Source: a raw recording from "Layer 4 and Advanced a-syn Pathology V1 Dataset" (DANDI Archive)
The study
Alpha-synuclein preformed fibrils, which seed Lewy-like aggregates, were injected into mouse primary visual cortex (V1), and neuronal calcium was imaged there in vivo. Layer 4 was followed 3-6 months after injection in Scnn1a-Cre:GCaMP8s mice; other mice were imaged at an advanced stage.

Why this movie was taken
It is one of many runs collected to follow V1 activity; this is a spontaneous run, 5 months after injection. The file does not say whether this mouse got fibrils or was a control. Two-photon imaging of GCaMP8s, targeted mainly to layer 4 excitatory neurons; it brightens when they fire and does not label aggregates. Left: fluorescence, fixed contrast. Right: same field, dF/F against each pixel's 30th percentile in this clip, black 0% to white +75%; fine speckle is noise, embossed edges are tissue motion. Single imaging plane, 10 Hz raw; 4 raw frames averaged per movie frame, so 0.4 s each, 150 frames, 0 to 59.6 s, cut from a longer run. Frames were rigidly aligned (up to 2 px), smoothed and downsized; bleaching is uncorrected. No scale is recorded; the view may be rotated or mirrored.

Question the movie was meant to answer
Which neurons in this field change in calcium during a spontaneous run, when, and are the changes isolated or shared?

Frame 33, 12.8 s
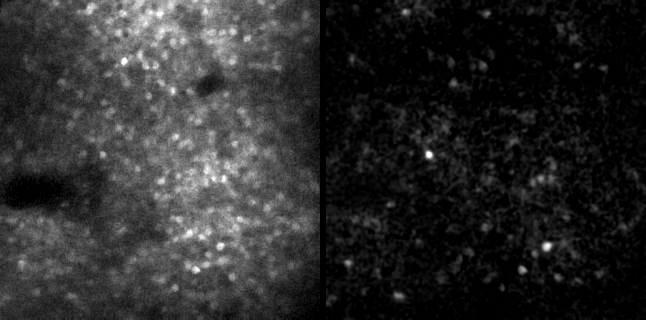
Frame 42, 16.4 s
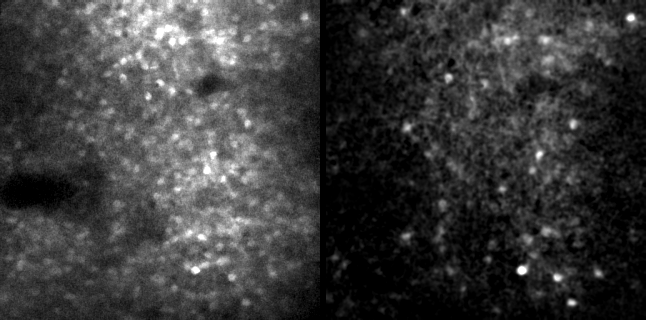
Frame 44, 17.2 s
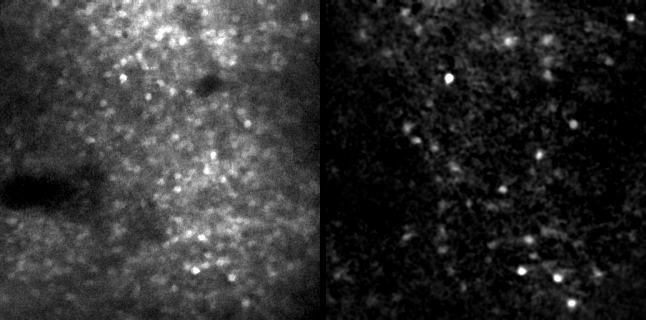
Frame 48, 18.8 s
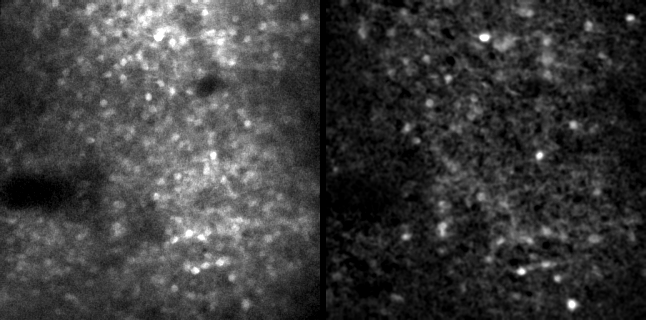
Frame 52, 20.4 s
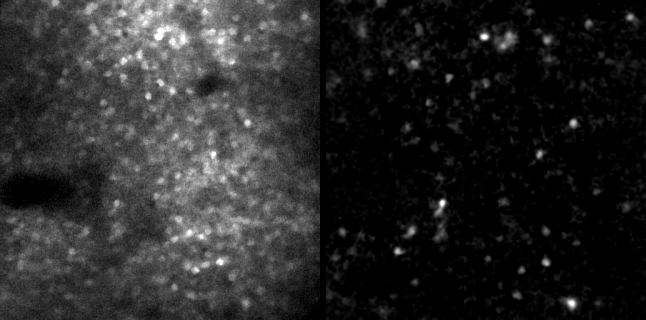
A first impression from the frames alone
The two lower-group bursts, 29 s apart, appear to reuse the same neurons, with the same cell active first. Frames: by position, the two strongest cells at 40.8 s coincide with two members of the row that was decaying at 11.6 s. The notes treat the bursts at 10.4 and 39.6 s as separate events. The row member raised at 8.4 s, before the first burst, appears to be the neuron bright at 38.8 s, just before the second burst is seen. The same cell is raised at 12.8-13.6 s, before another row member becomes strong and stays so (bright at 15.2-18.4 s). That gives up to three cases of an early cell followed about 1.6-2 s later by its neighbours. Established: cortical ensembles can reactivate spontaneously and some cells can bias their recruitment. Inference: this could be a recurring local ensemble with a preferred early member. Against a strict trigger, the early cell is also active at about 29-35 s without an obvious burst of the same followers, and very active cells can appear to lead by chance.

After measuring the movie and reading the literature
Three neighbouring neurons fire together again; leader unproven
In one minute of film from a mouse's visual cortex, the same three neighbouring neurons lit up together in two bursts 29 seconds apart; a fourth neighbour was active before both, but no more often than chance allows, so it cannot be called a leader.

Two brief bursts of calcium activity, at 10.0-10.4 s and 39.6 s, occur in the lower group of this V1 field. The first reader judged that they reuse the same neurons and that the same cell is active first. The decisive tests of leadership, the whole run with the early cell fixed in advance and then stimulation of it, cannot be made here. The tests that could be made support reuse in three cells and do not establish a leader.

Three cell bodies (B, C, F) fall at the same place to within 0.3 px in both bursts, while residual motion is at most 0.4 px. In an amplitude-weighted search of the whole field, they are the only tightly correlated nearby triple. None of 1000 surrogates using circular or +-4.8 s jitter shifts produced one, and their correlation persists with both bursts removed. C can fire strongly with little from B and F, so these are separate cells.

Some measurements go against a strong claim. The row is not reused whole: D and E join only the first burst and G only the second. Counting onsets alone, without amplitude, an overlap this large is common at a loose threshold (p 0.60-1.0) and borderline at a strict one (0.03-0.22), and a larger overlap lies elsewhere. There are also weaker co-activations at about 14.4, 16.8, 30.8 and 35.2 s, so the group is graded rather than a two-burst event.

The early cell A does start before both bursts, by about 3 s and 1.6 s. But A is on for about a third of the minute. Random placement of its onsets puts one ahead of both bursts 7-13% of the time, and 6 of 360 cells meet the same criterion where 4.4 are expected. Corrected for choosing A, its lagged score gives p=0.65 over the field and 0.09 among near neighbours. Only 2 of its 6 onsets precede a strong joint burst. A shared slow state or simple high activity would suffice; that is inference, since no behaviour is stored. With two strong bursts, a weak bias is not excluded.

Averaging to 0.4 s hides order within a burst but cannot create leads of seconds; cutting one minute from 300 s limits the sample. No other movie shows these cells, and 0 of 5 contain an equally tight triple.

The record reports nothing of the kind and no source paper was found. Recurring spontaneous ensembles are established in layer 2/3 of mouse visual cortex (PMC8376248); this is one small instance in a layer 4-targeted field. Fibril status is unknown, so nothing follows about disease.

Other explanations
1. A triggers or biases the group (about 10%). For: 4 of 6 A onsets (7.2, 12.0, 28.8, 38.0 s) are followed by some B/C rise, only 2 by a strong joint burst; A is elevated before 6 of 7 co-events (circular p=0.027 uncorrected; 40.4 s is part of burst 2, so 5 of 6 independent). Against: 2 of 6 onsets bring weak or no response; lag varies 0.8-3.2 s, long for monosynaptic drive; A is low before 16.8 s; family-wise p 0.09-0.65.

2. Shared slow state (locomotion, arousal, whisking) puts A and the group in the same active periods, about 7-18 s and 28-42 s (likely contributes to A's lead; no behaviour stored, untested). For: shifting A by 1.2-1.6 s later leaves its score about unchanged (0.26, 0.25), shifting 1.2 s earlier lowers it to 0.15, so no sharp latency. Against as the cause of B-C-F: their correlation survives +-4.8 s jitter tests.

3. Common visual or thalamic input to co-tuned neighbours (plausible for B-C-F). Screen state is not in the record; untested.

4. Neuropil, motion, focus, 4-frame averaging or excerpting (<5% for the trio). Against: compact somata, sub-pixel repeatability, annulus subtraction, residual motion at most 0.4 px. Averaging to 0.4 s could merge short sequences into apparent synchrony, so true within-burst order is unknown. It cannot make leads of 1.6-3 s, but one minute cut from 300 s limits the sample to two strong bursts.

5. Fibril pathology causing local synchrony: cannot be assessed; injection status is not recorded.

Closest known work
Nearest: PMC8376248 (passages read): ensembles in spontaneous and evoked activity of layer 2/3 visual cortex in awake mice, above shuffled data and reactivated on following days. Same: repeated co-activation of the same V1 neurons in spontaneous activity by two-photon. Differs: layer 2/3, many sessions, longer recordings; passages read do not address a preceding neuron, and the paper was not read in full. Left as new: only one small instance, in a field targeted to layer 4.
PMC8643497 (passages read): striatal fibril injection, layer 2/3 somatosensory cortex, raised spontaneous activity; pairwise correlation raised only during whisking. Same: fibril model, 10 Hz two-photon. Differs: area, layer, seeding site; pairwise correlation rather than repeated identity or order in the passages read.
PMC6658836 (passages read): adjacent neocortical pairs have heterogeneous correlation patterns (patch clamp, anaesthetised rat S1). Differs: method, area, timescale.
PMC9197391, PMC10312261, PMC7062672 (abstracts only): intrinsic excitability in ensemble formation; fast correlations are local; 'pioneer' neurons in simulated networks.
Searches for first-to-fire cells and single-cell influence returned no matching in vivo layer 4 result.

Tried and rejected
A's ROI was missed by the first detection, so a check's onset lead test used B by mistake (its circular p values 0.08/0.04 and 'active before both' list are discarded); redone with A in a check. The A-to-C lag correlation looked significant (no shift reached it), but A was chosen after seeing the movie and family-wise tests removed this. Onset-count scans did not make the B-centred overlap exceptional at most settings (p 0.03-1.0), and the large-rise triple search failed its own positive control. Order within a burst (D slightly before B and C at 10.0 s) is not resolvable at 0.4 s. Same-cell replication in rec_16239307 failed because the cells lie outside its frame. Raw 10 Hz data and the rest of the 3000-frame run were unavailable. With two strong bursts, the negative lead result is weak.

